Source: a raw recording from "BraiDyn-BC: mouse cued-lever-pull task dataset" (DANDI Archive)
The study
25 water-restricted, head-fixed mice were trained over 15 sessions to pull a lever with the right forelimb within 1 s of a tone and hold it for water, while the dorsal cortex was imaged. The collection was made to relate cortex-wide activity to movement and to behavioural change during learning.

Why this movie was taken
It is a routine excerpt from training day 11, not chosen for its content. Female VGluT1-Cre::Ai162 mouse, awake, GCaMP6s in excitatory neurons, imaged through intact skull; population calcium, not single cells. Left panel: blue-excited fluorescence, fixed contrast. Right panel: blue minus violet dF/F against each pixel's 25th percentile in the clip, -4.9% (black) to +25.6% (white); some blood-flow signal remains on vessels. Olfactory bulbs top, visual cortex bottom, left hemisphere left. 199 frames, 0.3 s each (9 raw frames averaged), 0-59.4 s; spatial scale not recorded. Tones (0.2 s): 3.8, 12.2, 16.9, 39.3, 48.3, 52.8, 59.3 s; missed at 12.2, too short a pull at 3.8, 39.3, 48.3, successful at the others. Water: 17.5, 53.3 s. Pulls and licks also occur between tones, e.g. 24.3, 27.9, 31.8, 44.4 s.

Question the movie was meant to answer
Does cortical activity change around tones, pulls, licks and water, where and when, and does it differ between cued, missed and uncued episodes?

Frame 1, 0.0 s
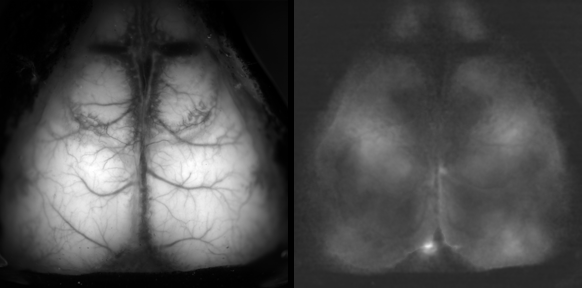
The system is the dorsal cortex of an awake mouse partway through learning a tone-cued lever pull. Excitatory neurons carry GCaMP6s, which brightens as spiking and synaptic input raise their calcium, so each pixel sums cell bodies and neuropil, weighted toward the upper layers. From front to back lie the olfactory bulbs, frontal motor areas, somatosensory cortex, and visual and retrosplenial cortex along the back. Callosal fibres and shared arousal and thalamic inputs normally keep the two hemispheres closely coupled. The trial sequence will probe how hearing the tone, pulling with the right forelimb (controlled mainly by left motor cortex), licking and receiving water recruit these areas.

Nearly 4 s before the first tone, the cortex is already moderately active, and the mouse is not still: a brief lever pull and the first lick contacts are recorded at 0.1 s. Calcium is raised by about 10% in roughly matching patches of both hemispheres, probably limb and trunk somatosensory cortex with adjoining motor cortex, and in posterior, probably visual, cortex, more strongly on the right. Medial frontal cortex stays near baseline. This fits movement, although GCaMP6s rises slowly enough that part of the signal probably began before the clip. The brightest spot, where the venous sinuses meet behind the cortex, follows vessels and is probably residual blood-flow or displacement signal rather than neuronal firing.

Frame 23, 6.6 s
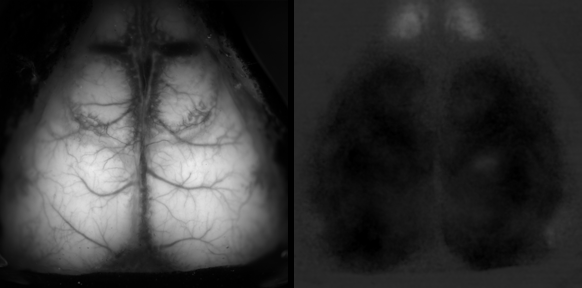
The cortex passes through two bilateral somatomotor activations, each tied to a recorded bout of pulling and licking, and only the second near a tone. Excitatory populations in limb and trunk somatosensory cortex climb to about 20% above reference by 0.9 s, as the first lick bout (0.1-0.9 s) ends, with weaker lateral frontal and visual signal and little in medial frontal cortex. Most areas are back at reference by 2.1 s, though weak limb foci last to 2.7 s. The activity at 0.0 s was therefore the start of this rise, probably driven by movement and its sensory feedback. By 3.3-3.6 s activity sits along medial frontal and retrosplenial cortex, probably an internally driven state, while left visual cortex dips below baseline.

The 3.8 s tone is followed by a short pull with licking (4.1-5.0 s). Frontal and somatosensory cortex rise together at 4.5 s and limb cortex peaks near 10% at about 5.1 s, half the first peak, while lateral patches, possibly barrel cortex, dip. The midline sinus is bright at the start of each bout, so it is probably a movement-linked vascular or displacement signal. Limb patches persist at 5.4 s, stronger on the right, so there is no left-sided bias for the right-forelimb pull; posture or general arousal may contribute.

By 6.6 s nearly all cortex is below its reference level, consistent with network quieting, though uncorrected blood signal could add to it. The olfactory bulbs, below reference at 4.5 s, rise from about 5.1 s, after limb cortex, and stay up, perhaps following sniffing.

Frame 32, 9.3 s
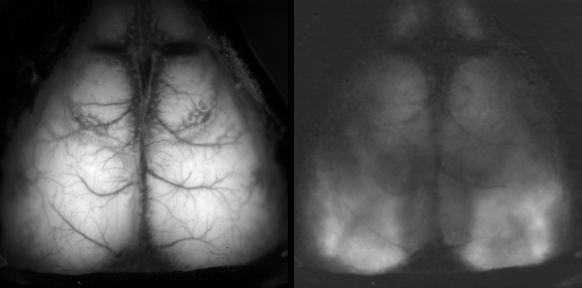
With no tone since 3.8 s, the cortex cycles through distinct, roughly mirror-symmetric network states, so the quieting at 6.6 s was a brief trough. Limb and trunk somatosensory cortex stays deeply below reference at 7.2-7.5 s while midline and posterior areas recover. By 7.8 s frontal motor, retrosplenial and lateral sensory cortex are active around the still-low limb areas, and visual cortex remains weak. The lever is pulled briefly at 7.8 and 8.4 s without licking, yet limb cortex averages no more than about 3% above reference, so a small lever movement does not bring the broad limb activation of the pull-and-lick bouts. The midline-frontal state could accompany this small action or be internally driven, like that at 3.3 s.

The pattern collapses by 8.4 s, leaving lateral patches, possibly posterior barrel cortex, and a small right limb focus. Between 9.0 and 9.3 s both visual cortices rise sharply, with weaker frontal activity and a clear border against retrosplenial cortex. That areal border favours neuronal recruitment over blood flow; arousal, eye movement or spontaneous activity could drive it. The olfactory bulbs fade and return out of step with cortex, compatible with, but not proof of, sniffing.

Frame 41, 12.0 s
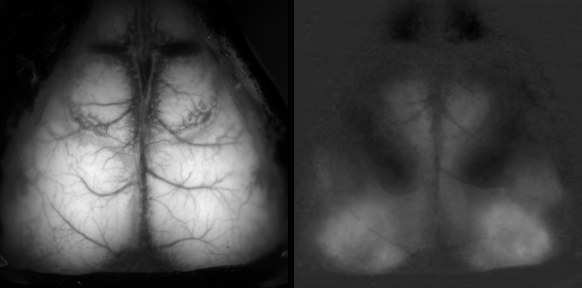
Before the 12.2 s tone that the mouse will miss, the cortex falls into a deep but selective quiet, then settles into a visual-dominated state with little somatosensory activity. At 9.6 s frontal motor cortex strengthens as the centre of each visual region fades, leaving a raised rim, perhaps higher visual areas outlasting primary visual cortex.

By 10.2 s lateral somatosensory and central visual cortex lie well below reference, while medial frontal and retrosplenial cortex stay modestly raised. This spared midline network resembles that at 3.3 s. The fall is fast for GCaMP6s decay alone, so uncorrected blood signal may deepen it.

Visual cortex recovers by 10.8 s, becomes right-dominant at 11.4 s, and is nearly symmetric at 12.0 s, so hemispheric coupling loosens briefly. Limb cortex recovers only partly. No limb-dominated activation like that at 1.2 s appears, perhaps reflecting stillness or disengagement, but one trial cannot link this state to the miss. The bulbs fluctuate separately and end low.

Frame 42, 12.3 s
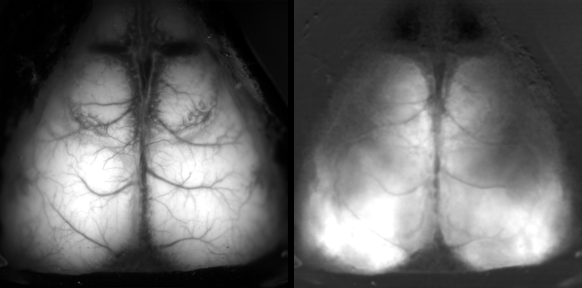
Within about 0.4 s of the missed tone's onset, excitatory populations across much of the dorsal cortex activate together, far more strongly than at 4.5 s after the first tone. Visual cortex leads in size, with the left reaching the display limit and now exceeding the right. Retrosplenial, medial frontal and medial limb cortex also rise, while lateral frontal and forelimb somatosensory cortex rise far less. The speed, areal borders and weaker change over large vessels favour calcium entry during firing over slower blood-flow change.

The tone may have triggered this through auditory and arousal pathways, with the far lateral rise perhaps including auditory cortex. However, visual cortex was already active, and a spontaneous wave could coincide with the tone. A coincident movement is less likely, as no pull or lick is recorded and body movement is well below the session average. Strong cortical recruitment is therefore not enough to produce the trained action, and the quiet state before the tone did not prevent it. The bulbs stay low, which argues against a brightness change common to the whole field.

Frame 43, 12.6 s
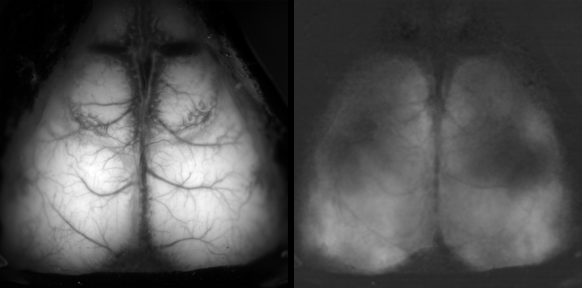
The cortex-wide activation around the missed tone is brief: within 0.3 s it collapses almost everywhere, while keeping much of its areal pattern. Left visual cortex falls from the display limit to about half of it and still leads the right, which falls further in proportion. Both visual areas stay highest, with a weaker residue along retrosplenial and medial frontal cortex. Blue-excited fluorescence also dims, so the drop is not created by the violet subtraction alone.

Synchronous firing has probably ended, leaving calcium to be cleared and buffered. So large a fall is quick for this sensor: in Thy1-GCaMP6s mice the half-decay averaged about 0.4-0.65 s (PMC4177405). Blood signal or tissue movement may therefore have exaggerated the peak or the fall.

Lateral somatosensory cortex, including probable barrel cortex, drops back toward reference. No sustained left motor or forelimb activation follows, consistent with the missed pull, although a tone response and a coincident spontaneous wave remain indistinguishable. The bulbs move back toward reference as cortex falls.

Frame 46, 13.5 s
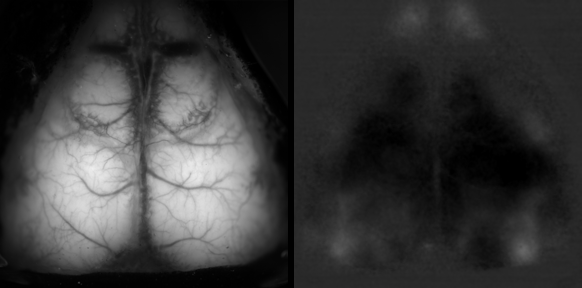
The cortex swings from cortex-wide activation into a deep quiet, area by area. Lateral and limb somatosensory cortex falls below reference first, by 12.9 s, and sinks further. Retrosplenial cortex follows at 13.2 s and medial frontal motor cortex by 13.5 s, so the midline network spared at 10.2 s is now lost too. Visual cortex falls last, and the centre of the right visual area drops below reference while posterolateral foci remain in both hemispheres, perhaps higher visual areas outlasting primary visual cortex, as at 9.6 s.

Synchronous firing is probably followed by reduced excitatory drive. Increased blood flow about a second after the peak could also absorb light and deepen the dip if incompletely corrected; the midline sinus now standing out is probably vascular.

No left motor activation appears through the 1 s response window, consistent with the miss. The bulbs instead rise by 12.9 s and are still raised at 13.5 s, possibly reflecting sniffing.

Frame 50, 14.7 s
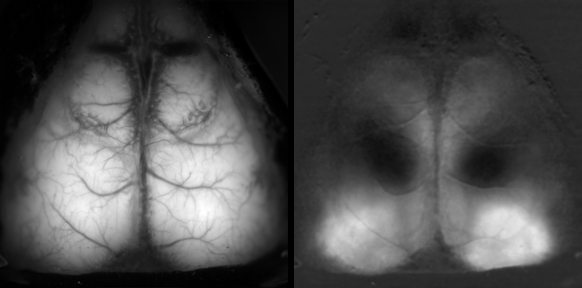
Visual cortex bursts into activity in both hemispheres with no new tone, ending more than a second of quiet. The quiet eases at 13.8 s, then deepens again in somatosensory and medial frontal cortex. Lateral visual areas begin recovering at 14.4 s, and by 14.7 s most of visual cortex is strongly raised, retrosplenial and medial frontal cortex moderately. Limb and trunk somatosensory cortex stays low, an island within the active network.

Blue-excited fluorescence also brightens over visual cortex while its vessels stay darker, favouring calcium entry during synchronous firing. Relief-like skull edges show a very slight image shift, but a small shift cannot create such broad areal patterns. The mouse is nearly still, with no pull or lick recorded and body movement at about a fifth of the session average, so a spontaneous wave is more likely than movement-linked arousal.

This resemblance to 12.3 s, now 2.5 s after the tone, weakens the case that the tone caused that activation. The bulbs fall as cortex rises, as they rose when it fell after 12.3 s.

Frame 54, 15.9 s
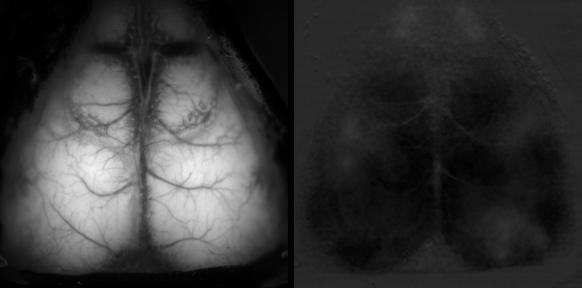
The cortex ends its visual burst and sinks into another widespread quiet, about a second before the next tone. Visual cortex holds most of its activity through 15.0 s, then drops steeply by 15.3 s. Medial frontal cortex outlasts retrosplenial cortex slightly, and by 15.6 s only a weak right visual focus stands out. Limb cortex briefly recovers toward reference as the visual areas fall, then sinks again by 15.9 s with frontal and posterior cortex. Small lateral somatosensory patches, clearest on the left, stay near or just above reference.

Synchronous excitation has probably ceased, but vessels and the midline sinus now stand out against dark tissue, so incomplete blood-signal correction may deepen the trough.

Strong visual activity has now recurred near 9.3, 12.3 and 14.7 s, only once beside a tone, which favours spontaneous or arousal-linked fluctuations over repeated tone responses. The bulbs rise as cortex falls, extending their opposition; sniffing or a shared optical effect could contribute.

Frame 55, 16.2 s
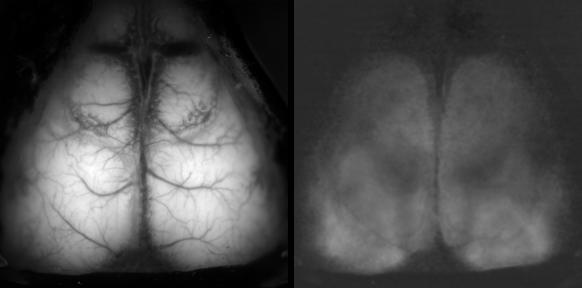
Excitatory populations across almost the whole dorsal cortex switch from quiet to moderate activity within 0.3 s, about 0.7 s before the 16.9 s tone, so that tone cannot be the cause. Both visual cortices rise most, along their posterior and lateral margins, perhaps including higher visual areas. Retrosplenial, medial frontal and motor cortex join almost symmetrically, as does left lateral somatosensory cortex, probably barrel cortex. Paired patches at the back of the limb areas, probably trunk or parietal cortex, rise less, to about 3-4% against 6% for the cortex as a whole, so recruitment is broad but still follows areas.

The sinus and vessels, which stood out during the trough, are now darker than the tissue beside them, favouring synchronous calcium entry over blood signal. A spontaneous or arousal-linked wave is likely; no pull or lick is recorded since 8.4 s. Because activity is already rising, the response to the coming successful trial must be judged against this changing baseline.

The bulbs fall as cortex rises, repeating the opposition.

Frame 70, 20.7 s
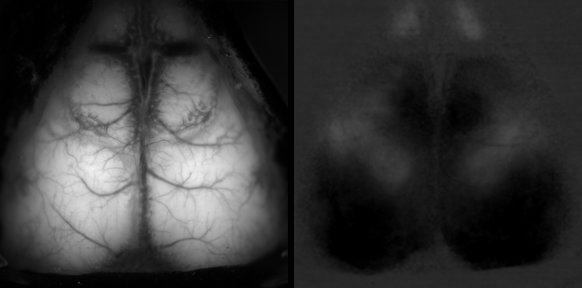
The cortex moves from a fading pre-tone wave into a sustained somatosensory and frontal motor state during the successful pull. The wave peaks at 16.5 s and by 16.8 s, just before the tone, has shrunk to mainly midline and posterior areas. Limb/trunk somatosensory and lateral frontal cortex switch on in both hemispheres by 17.4 s, as licking (17.2 s) and pulling (17.3 s) begin and too early for drinking to explain much of it. At 17.7 s, 0.2 s after water delivery, paired medial frontal patches and visual and lateral sensory cortex are low beside them. The limb areas are strongest at 18.6-19.5 s, nearly equal on the two sides, and activity spreads laterally at 19.8 s.

Pulling and licking both continue to 19.3 s, so this late peak falls within the movement and cannot be split between pull, licking and drinking; its bilateral form suggests that licking and posture add to the right-forelimb pull. The missed trial instead recruited visual cortex, briefly. The bright sinus at 17.4-17.7 s is probably vascular or displacement signal.

By 20.7 s, visual and medial frontal cortex are far below reference, with faint limb activity remaining. The bulbs rise alongside limb cortex by 18.6 s, so their opposition to cortex is not general.

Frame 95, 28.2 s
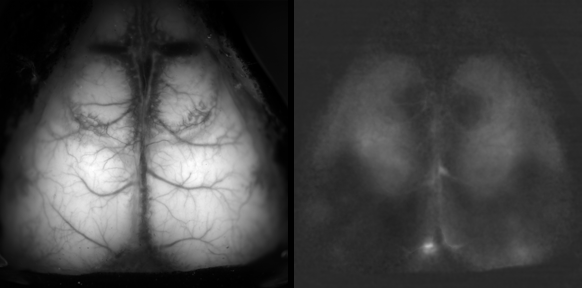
Excitatory populations in limb somatosensory and frontal motor cortex activate with uncued behaviour much as they did around the rewarded pull, but more weakly when the lever moves without licking. With a brief pull at 21.5 s, left-stronger somatosensory activity returns, averaging about 7% at 21.6-21.9 s, then falls almost to reference by 23.1 s. By 23.7 s visual cortex is well below reference beside slightly raised midline cortex. At 24.6 and 28.2 s, each 0.3 s after a pull-and-lick episode begins, both limb areas and lateral frontal cortex are active around low medial frontal patches, as at 17.7 s; visual cortex joins clearly only at 24.6 s.

The limb areas are strongest at 25.5-25.8 s, more on the left, as unrewarded licking continues to 25.6 s, before fading by 27.0 s and giving way to quiet at 27.6 s. This late peak resembles 18.6-19.5 s but comes without tone or water, so neither is needed; licking, sensory feedback or posture could sustain it.

The midline sinus brightens at the start of both pull-and-lick episodes but not with the 21.5 s pull, suggesting venous or tissue displacement linked to licking or larger body movement, which may also contaminate nearby cortex. The bulbs rise later than limb cortex, peaking at 22.2 and 26.7 s, perhaps reflecting sniffing.

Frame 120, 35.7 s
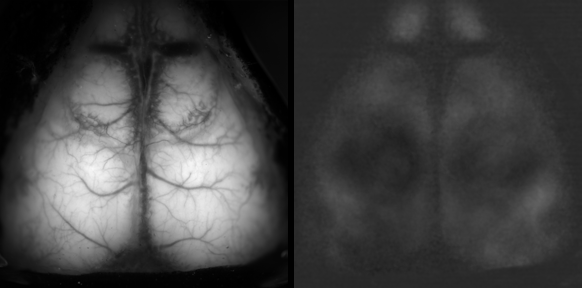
Excitatory populations repeat a two-stage sequence around uncued pulls and licks: broad frontal and limb recruitment, then a narrower somatosensory phase. Limb activity from the 27.9 s episode peaks at 28.8-29.1 s, much stronger on the left, and by 29.4 s is more even between paired, probably hindlimb/trunk areas. Between episodes, at 30.6 s, cortex falls deeply, visual areas most, sparing retrosplenial cortex.

At 31.8 s the next pull-and-lick episode again brings broad activity around low medial frontal patches, with a bright, probably displaced or vascular sinus. Limb cortex peaks at 32.1 s, left-stronger, but right-stronger foci remain at 33.3 s, and right visual cortex outlasts the left through 34.2 s. No water is given, which favours sensory feedback, licking or posture as the source of the late phase.

At 34.5 s limb cortex is back at reference while both visual cortices activate strongly without a tone. By 35.1-35.4 s activity has shifted to medial frontal and retrosplenial cortex while limb cortex is only slightly raised, although a brief pull (35.2 s) and lick contact (35.4 s) are recorded. As at 7.8 s, a small action does not bring the full limb pattern. By 35.7 s this fades, leaving modest frontal and lateral, perhaps posterior barrel or auditory, activity around quiet limb areas.

The bulbs rise with the limb foci and fall in the deep quiet, so they do not simply oppose cortex.

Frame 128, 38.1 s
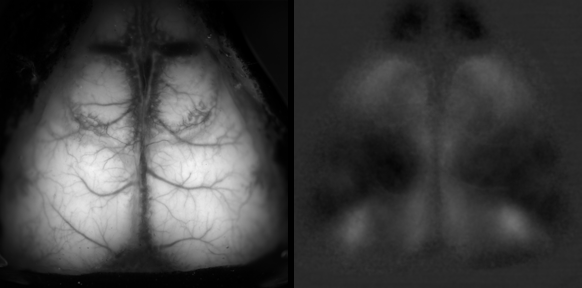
Visual cortex first activates mainly in the right hemisphere, then the cortex moves into a bilateral midline-frontal state, with no tone sounding and the mouse almost motionless. By 36.0 s somatosensory cortex falls below reference while right visual cortex rises, strongest at its back edge. The activity concentrates in right visual cortex at 36.6-36.9 s, and the left stays weak. Right visual cortex also led the left at 33.0-34.2 s; a local spontaneous event or left-eye input could explain it.

By 37.2 s small paired foci remain over deeply quiet limb and motor cortex. Frontal and retrosplenial cortex then rise together by 37.5 s, posterior visual margins dip at 37.8 s, and the foci, weak by then, strengthen again at 38.1 s. Because they return after fading, they are probably recruited in their own right rather than merely outlasting primary visual cortex; higher visual areas remain a guess.

Limb cortex stays low, resembling the midline-frontal state at 7.8 s and unlike the pull-and-lick episodes. The bulbs fall as frontal cortex rises, deeply by 38.1 s. The 39.3 s tone will meet a changing baseline.

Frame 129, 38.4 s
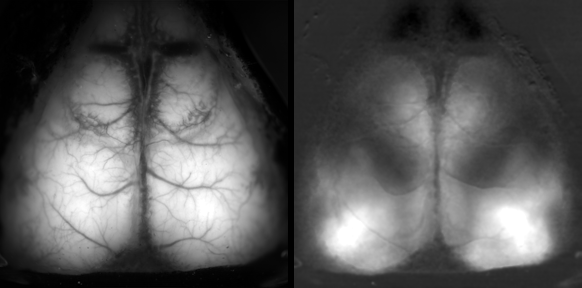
Visual cortex bursts in both hemispheres within 0.3 s, 0.9 s before the 39.3 s tone, so that tone cannot be the cause. The paired posterolateral foci present at 38.1 s become the burst's most intense parts, reaching the display limit on both sides as activity fills the surrounding visual areas. Their strengthening at 38.1 s was thus probably the burst's leading edge. The near-symmetric rise also ends the right-sided visual bias of 36.0-36.9 s.

Retrosplenial cortex rises moderately, and frontal activity shifts from an anterolateral arc to medial frontal cortex. Limb and trunk somatosensory cortex stays comparatively low, as at 14.7 s and opposite to the pull-and-lick episodes. Blue-excited fluorescence brightens over visual cortex while vessels stay darker than the tissue, favouring synchronous calcium entry. Relief-like skull edges show a very slight image shift, but no pull or lick is recorded since 35.4 s and body movement has been low, so a spontaneous wave is more likely than movement-linked arousal. The bulbs stay low.

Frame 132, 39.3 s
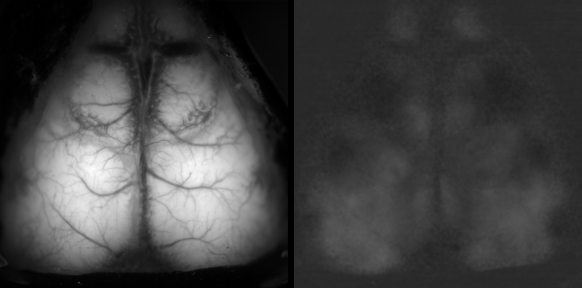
The visual burst ends before the 39.3 s tone, but the cortex shuts down in stages. By 38.7 s both visual areas are falling from the display limit, the left more than the right, while activity spreads from medial frontal cortex across most of frontal motor cortex, with no tone yet. The burst therefore outlasts its visual peak at the front, probably through recruitment along long-range cortical connections or shared arousal drive. By 39.0 s the sharp areal borders have softened to a weak bilateral elevation, and the low limb island has almost merged with its surroundings.

As the tone arrives, most cortex lies near reference, with weak visual activity remaining and lateral frontal and lateral somatosensory patches slightly low. Firing has probably subsided, though the fall is again fast for GCaMP6s clearance alone, so blood signal may contribute. No tone or left motor response is visible yet; GCaMP6s rise time makes this frame too early to exclude one. The bulbs climb from deep below reference to slightly above it, again opposing cortex.

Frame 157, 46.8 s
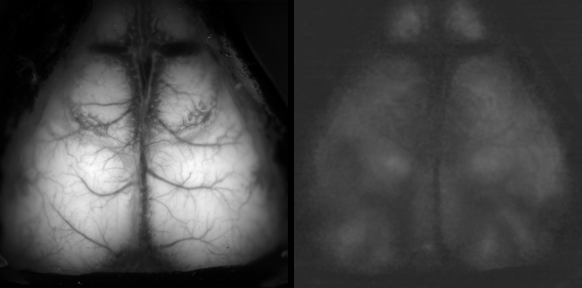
The cortex answers the short, unrewarded cued pull with the same two-stage somatomotor sequence seen in rewarded and uncued episodes. Limb cortex and the sinus start rising at 39.6 s, as pulling and licking begin (39.5 s). At 40.5 s limb somatosensory and lateral frontal cortex are strongly active around low medial frontal patches, with most visual cortex weak. Somatosensory activity intensifies and spreads laterally to a peak at 41.7-42.0 s, after the recorded pull and licks end at 41.0 s and in the 2 s with the strongest body movement so far, so posture and sensory feedback are likely sources and water is not needed. The left leads at 41.7 s, but the right leads by 42.3 s, so the bias reverses within one episode and is a poor sign of right-forelimb control. At 43.2 s right-stronger limb activity remains while lateral frontal and retrosplenial cortex fall below reference.

The uncued episode at 44.4 s begins with a bright sinus and only weak frontal activity, so the vascular or displacement signal leads the slower calcium signal. By 44.7-45.3 s lateral frontal and limb cortex show the full somatomotor pattern, about as strong as at 28.2-29.4 s. Limb foci narrow by 45.6 s, right-stronger, alongside right-dominant visual activity, and modest broad activity remains at 46.8 s.

The bulbs are near reference at 40.5 and 44.4 s and rise late, peaking at 42.6 and 45.6 s, perhaps through sniffing.

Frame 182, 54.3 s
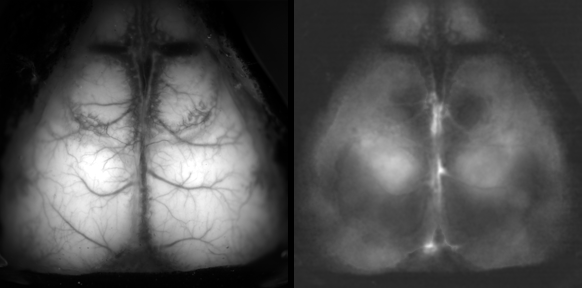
Excitatory populations in lateral frontal and limb somatosensory cortex activate in both cued trials, although only the second pull earns water and in that trial the rise starts before the tone. At 48.0 s limb and lateral posterior cortex are at or below reference. Licking and pulling begin at 48.5-48.6 s, and by 49.2 s frontal and limb areas are active around low medial frontal patches. Limb activity peaks near 15% at 49.5 s and is almost as strong at 50.7 s, a second after the last lick. The cortex then falls deeply quiet by 51.9 s, except for a left visual focus, so quiet 0.9 s before a tone does not prevent success.

At 52.5 s, before the 52.8 s tone and any recorded pull or lick, limb cortex has already risen to about 5% and the sinus is brightening. The mouse was probably already moving, so what follows is not purely a response to the tone. At 53.1 s, as pulling begins and just before water, the full somatomotor pattern is back, and limb activity strengthens by 54.3 s, probably through sensory feedback and licking. It is left-stronger here but near even after the 48.3 s tone, and the 39.3 s failure switched sides, so this bias does not track outcome. The bright, probably vascular or displaced sinus lasts to 54.3 s, matching a longer bout of pulling and licking than in the failed trial.

The bulbs peak at 51.0 s after the first tone; in the second trial they dip at 53.7 s and are rising again by 54.3 s.

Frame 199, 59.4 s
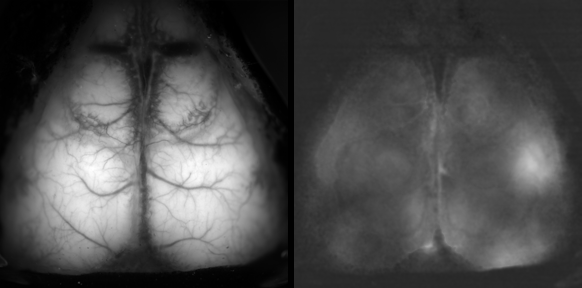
Excitatory populations complete the second rewarded sequence, then uncouple across the hemispheres before the last tone. Limb somatosensory activity stays strong at 55.2-56.1 s and spreads into lateral somatosensory cortex as frontal cortex fades. Licking ended at 54.5 s and pulling at 54.7 s apart from a brief pull at 55.9 s, but body movement stays high, so posture and sensory feedback are likelier sources than drinking. The sinus signal along the midline is largely gone by 55.2 s, so the limb response outlasts it and is not simply displacement. By 57.0-57.6 s left limb activity shrinks to a compact focus, while the right keeps broader, moderate somatosensory activity and a small visual focus. The bulbs peak at 55.2-55.5 s and then fade, perhaps tracking sniffing.

By 58.5 s retrosplenial cortex recovers while right visual cortex becomes active and right lateral somatosensory cortex, probably barrel cortex, strengthens; the left shows only a small visual focus. The right lateral activity grows from about 5% at 57.6 s to 12% at 59.1-59.4 s. Having preceded the 59.3 s tone, it is not tone-evoked; left-whisker contact or a local spontaneous event could drive it. The sinus brightens again, perhaps with movement onset, but the clip ends before the somatomotor response to this successful trial can be judged.

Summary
Excitatory populations across the dorsal cortex alternated mainly between two network patterns. In the somatomotor pattern, limb somatosensory and lateral frontal cortex rose in both hemispheres around low medial frontal patches, then activity concentrated in limb areas or spread laterally, probably through sensory feedback, licking and posture. It appeared with every bout of combined pulling and licking (about 0.0-1.2, 4.5-5.4, 17.4-20.1, 24.6-26.7, 28.2-29.7, 31.8-33.0, 39.6-43.0, 44.7-45.6, 49-51 and 53-57 s), with a bright sinus at bout onset that is probably vascular or displacement signal. Brief pulls gave little of it (7.8, 35.2 s) or a weaker version (21.5 s). Limb activity followed body movement closely across the clip (rank correlation 0.88 over 2 s periods); visual activity did not (0.12).

In the other pattern, visual cortex burst, often with retrosplenial and medial frontal cortex, while limb cortex stayed comparatively low (9.3, 12.3-12.6, 14.7, 34.5, 38.4 s), always when body movement was well below average. The pre-tone wave at 16.2-16.5 s was more even. Bursts usually collapsed within about a second into areal or widespread quiet, consistent with synchronous firing ending, although blood signal may deepen the falls. Hemispheres were usually coupled but briefly diverged, as at 36.0-36.9 and 57.6-59.4 s. Shared arousal, thalamic and callosal connections could explain both coupling and switching.

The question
The movie answers partly. Activity clearly changes around pulls and licks, in limb and lateral frontal cortex, within about 0.3 s of their onset, and often outlasts them by about a second. Rewarded, short cued and uncued bouts share this sequence, including the uncued one at 44.4 s, which was as strong as that at 27.9 s. The second rewarded episode lasted longest, but so did its pulling, licking and body movement, so reward has no separable effect here. Limb side bias did not track outcome and could reverse within one episode (41.7-42.3 s). Before the 52.8 s tone limb activity was already rising.

The single miss differed: visual-dominated activity at 12.3-12.6 s, then quiet without the motor sequence. Similar bursts without tones (14.7, 38.4 s), and in a resting clip of the same mouse, prevent calling it a tone response. Pull, lick and water effects overlap, there are few trials, and the last tone's response is cut off.

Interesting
First, visual-midline bursts come in stillness and leave limb cortex low, whereas pull-and-lick bouts recruit the reverse pattern (38.4 versus 40.5 s). This could be switching between internally driven and movement states. Abnormal large, brief events occur in some GCaMP6 mouse lines but were typically absent from visual cortex (PMC5604087), so they are a less likely but untested explanation. I am fairly confident of the pattern, not its cause; face video, pupil and local field potential records, plus many bursts, would test it.

Second, the bulbs rise about 0.6 s after limb cortex, here and in two other clips of this mouse, and are below reference during most visual bursts (12.3, 14.7, 34.5, 38.4 s), though not at 9.3 s. Faster sniffing after movement could explain the lag; a shared optical or movement effect is possible. Confidence is moderate for the lag, low for its cause. Nasal airflow recording and GFP-only control mice would separate these.

Third, one hemisphere sometimes activates nearly alone: right visual cortex at 36.0-36.9 s and right lateral somatosensory cortex at 58.5-59.4 s. This suggests one-sided sensory input or a local spontaneous event. I am confident of the asymmetry, unsure of its source; whisker and eye video, whisker trimming and mapping of barrel and visual areas would test it.

